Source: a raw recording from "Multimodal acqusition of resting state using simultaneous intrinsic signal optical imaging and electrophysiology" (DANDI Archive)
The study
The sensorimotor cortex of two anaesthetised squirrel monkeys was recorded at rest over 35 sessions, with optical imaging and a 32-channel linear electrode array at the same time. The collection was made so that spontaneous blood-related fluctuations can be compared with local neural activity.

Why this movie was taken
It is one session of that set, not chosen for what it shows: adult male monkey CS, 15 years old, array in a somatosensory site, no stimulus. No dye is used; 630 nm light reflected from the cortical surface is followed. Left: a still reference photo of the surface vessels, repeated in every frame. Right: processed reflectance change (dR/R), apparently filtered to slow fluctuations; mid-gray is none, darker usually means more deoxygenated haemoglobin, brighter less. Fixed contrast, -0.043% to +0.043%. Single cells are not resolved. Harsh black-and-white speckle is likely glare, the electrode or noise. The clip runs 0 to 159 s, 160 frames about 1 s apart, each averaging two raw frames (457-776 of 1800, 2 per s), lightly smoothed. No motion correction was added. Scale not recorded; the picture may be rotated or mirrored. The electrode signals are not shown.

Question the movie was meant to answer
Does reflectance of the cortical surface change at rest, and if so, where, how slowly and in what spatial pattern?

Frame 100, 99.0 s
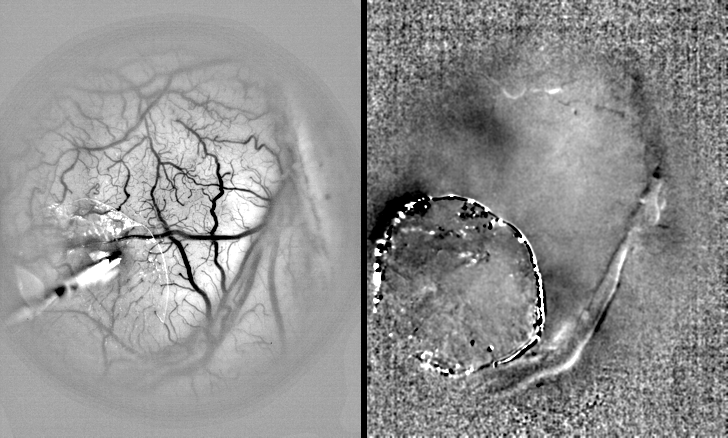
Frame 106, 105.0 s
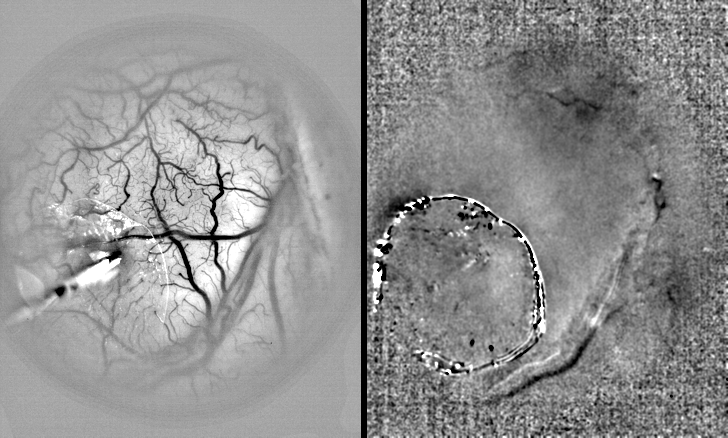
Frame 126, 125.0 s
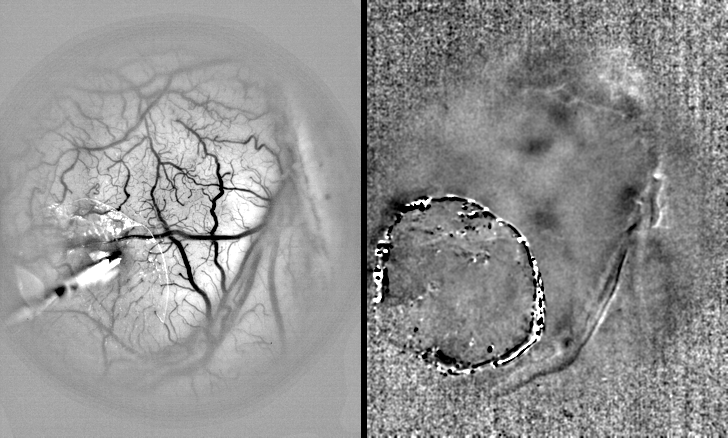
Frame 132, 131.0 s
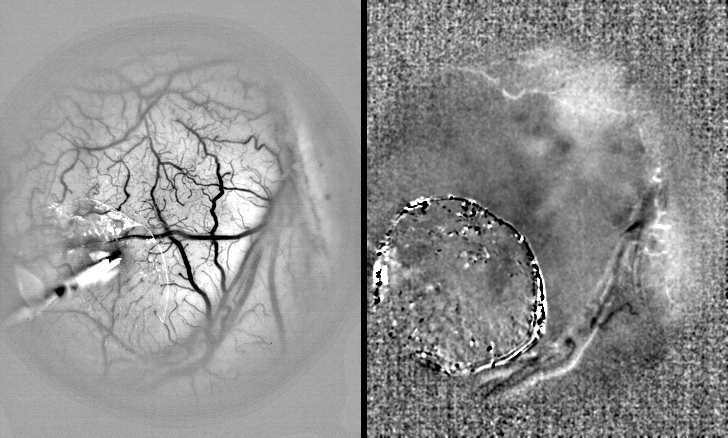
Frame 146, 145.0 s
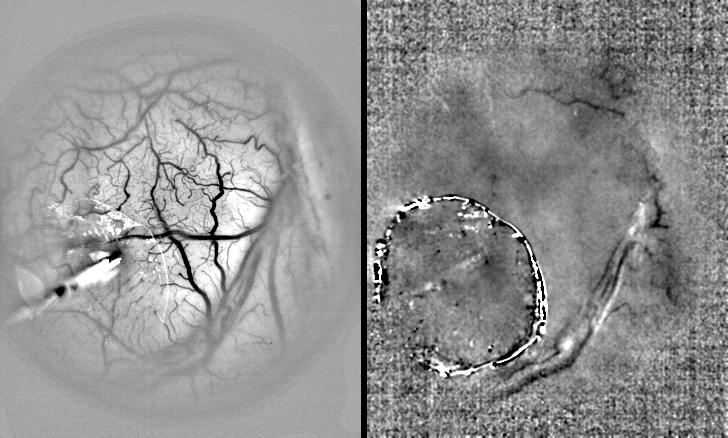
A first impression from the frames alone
A sign boundary travels along one surface vessel, so one vessel carries opposite phases at once. Seen: at 99 s the marginal stretch is dark while inner segments are bright. At 104-105 s the dark part has advanced and only a bright tip remains ahead of it. At 109-113 s the inner branches are dark while the marginal stretch has cleared, and at 118 s only the innermost branches stay dark. Brightness then repeats the order, full-length at 127 s, inner bend at 131 s and innermost branches at 136-140 s. At 22-23 s and 57 s the vessel also shows mixed signs. The front takes roughly 8-15 s to cross the visible vessel, far longer than blood transit or a pressure pulse would normally need along a surface artery (established). Inference: a slow front of wall tone, such as coupled smooth-muscle oscillators with a phase gradient, fits better than moving blood. Fading was nearly simultaneous at 152-157 s, so the gradient can collapse.

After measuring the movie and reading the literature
One vessel shows opposite brightness changes at once
In one resting anaesthetised monkey, one surface vessel carries brightened and darkened stretches at the same moment, and in four of eight switches the change of sign was best placed at a fork once the surrounding tissue signal was subtracted, but this was not clearly repeated in a second session.

What could not be tested comes first: there are no unfiltered frames, diameters, flow data or scale, so wall tone, vessel type and direction relative to flow are unknown. The one repeat session did not clearly reproduce the break described below.

The first reader saw something real. A thin vessel repeatedly holds bright and dark stretches at the same moment, in 26 of 160 frames by local contrast. This is far above displaced tissue paths, and the single-peaked profile argues against sideways movement.

The travelling boundary is less secure. The bright 'tip' at 99-104 s is the root of a second branch at a fork. After flank tissue is subtracted, the outer branch darkens at 96.5-97.4 s and the stem at 103.3-104.5 s, and correlations form two blocks meeting at the fork. A freely placed step falls at the fork in four of eight transitions, but only the one near 100 s is clean (0.79 against 1.91 s); one of eight prefers a ramp and three are undecided. The step model has an extra parameter.

Evidence against my reading matters. Raw crossings near 100 s are graded, and the raw gap at the fork is small, so the large step depends on assuming that tissue background adds to the vessel signal. The second branch is not tied to the stem more than the outer branch is. The outer branch leads in seven of eight transitions here, which a travelling front would also give. Brightening near 125 s was almost simultaneous in the raw signal.

In rec_16217853, what appears to be the same vessel shows mixed signs in 16 frames, but the outer part leads in five of eight transitions and the stem in three, without a clear block break. Four other vessels also show mixed signs, with no common direction.

Processing could contribute. Frame averages are flatter than expected, suggesting removal of a frame-wide mean, so raw bright and dark are relative. Filtering, two-frame averaging and a 160 s excerpt can alter timing and the number of events, and motion proxies correlate with the vessel traces. A common offset cannot produce the local opposite signs.

My best explanation is loosely locked slow vasomotion or perfusion in neighbouring branches, about 45%; a continuous front remains at about 25%. The nearest opened paper, PMC6099526, reports phase differences up to 15 s and small vessels belonging to separate oscillating regions. Travelling vasomotion along arteries is also known (PMC12715225). The record mentions none of this. What is left as new is a possible step at one fork, in one session.

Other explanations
(a) Continuous front of wall tone along one tube. For: graded raw crossings at about 100 and 143 s, ramp at about 22 s, outer first in 7 of 8. Against: near-synchronous switching within each branch in local contrast at about 100 s; mixed lead in the second session; no diameter data. About 25%.
(b) Venous confluence, A and B draining different tissue and the stem carrying a mixture. For: A and B form a Y; in the second session B overlies a dark vessel in the 630 nm photo. Against: A plus B explains 35% of stem variance. Artery or vein undecided. About 15%.
(c) Regional tissue or neural gradient that the vessel follows. For: tissue lag map, flanks lag inward 1.9-8 s, displaced paths show 7-9 s inner lags. Against: vessel contrast over its own flanks still shows opposite signs. About 10%.
(d) Processing or motion as the whole cause. Frame means are too flat (sd 0.27-0.53 against 3.5-4.0 block-shifted; main 1.07 against 2.46), suggesting frame-mean removal, so raw zero is arbitrary. Motion proxies correlate 0.49-0.77 with vessel traces. Against: local contrast is immune to a common offset; profiles are single-peaked. About 5%.

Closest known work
Nearest: PMC6099526 (passages opened): human cortex, regional slow oscillations with continuous phase differences up to 15 s, about 1 mm/s; small vessels take part in one oscillating region and not another. Same: delays of this size, neighbouring vessels behaving separately. Differs: about 0.1 Hz, human, no step at a fork.
PMC12715225 (opened): anaesthetised rat, slow vasomotion as a travelling wave along surface arteries, proximal leading, about 2-3 s lag. Differs: about 0.1 Hz, arteries identified.
PMC12361817 (opened): mouse; its introduction cites that neighbouring arterioles may oscillate independently or carry waves in opposite directions.
PMC12159494 (opened): rat, vasomotor travelling waves 0.1-0.8 mm/s, inflamed cortex.
Not opened, known only from reference lists: Munting 2023, Broggini 2024 (two ids tried, checks, gave unrelated papers), Rayshubskiy 2014 (not in open collection).
Left as new: only a possible step at a fork, in one vessel of one squirrel monkey session. These unopened papers may already contain it.

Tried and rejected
Raw kymograph alone: surrounding tissue adds a graded lag. Stable inward delay: average 2-5 s, differs between halves, raw coupling test borderline. Pure noise: rejected by displaced paths. Frame-mean subtraction as full cause: rejected by local contrast. Stem as a mixture of A and B: weak, R2 0.35; side-by-side streams: both stem edges correlate similarly with A (0.59, 0.61) though B differs (0.72, 0.60), no clear support. Stem and A as one unit: not supported (R2 0.25). Speed in mm/s: no scale. A check failed and was rerun as 34; search 33 was refused. No calls remained for a further test after review.

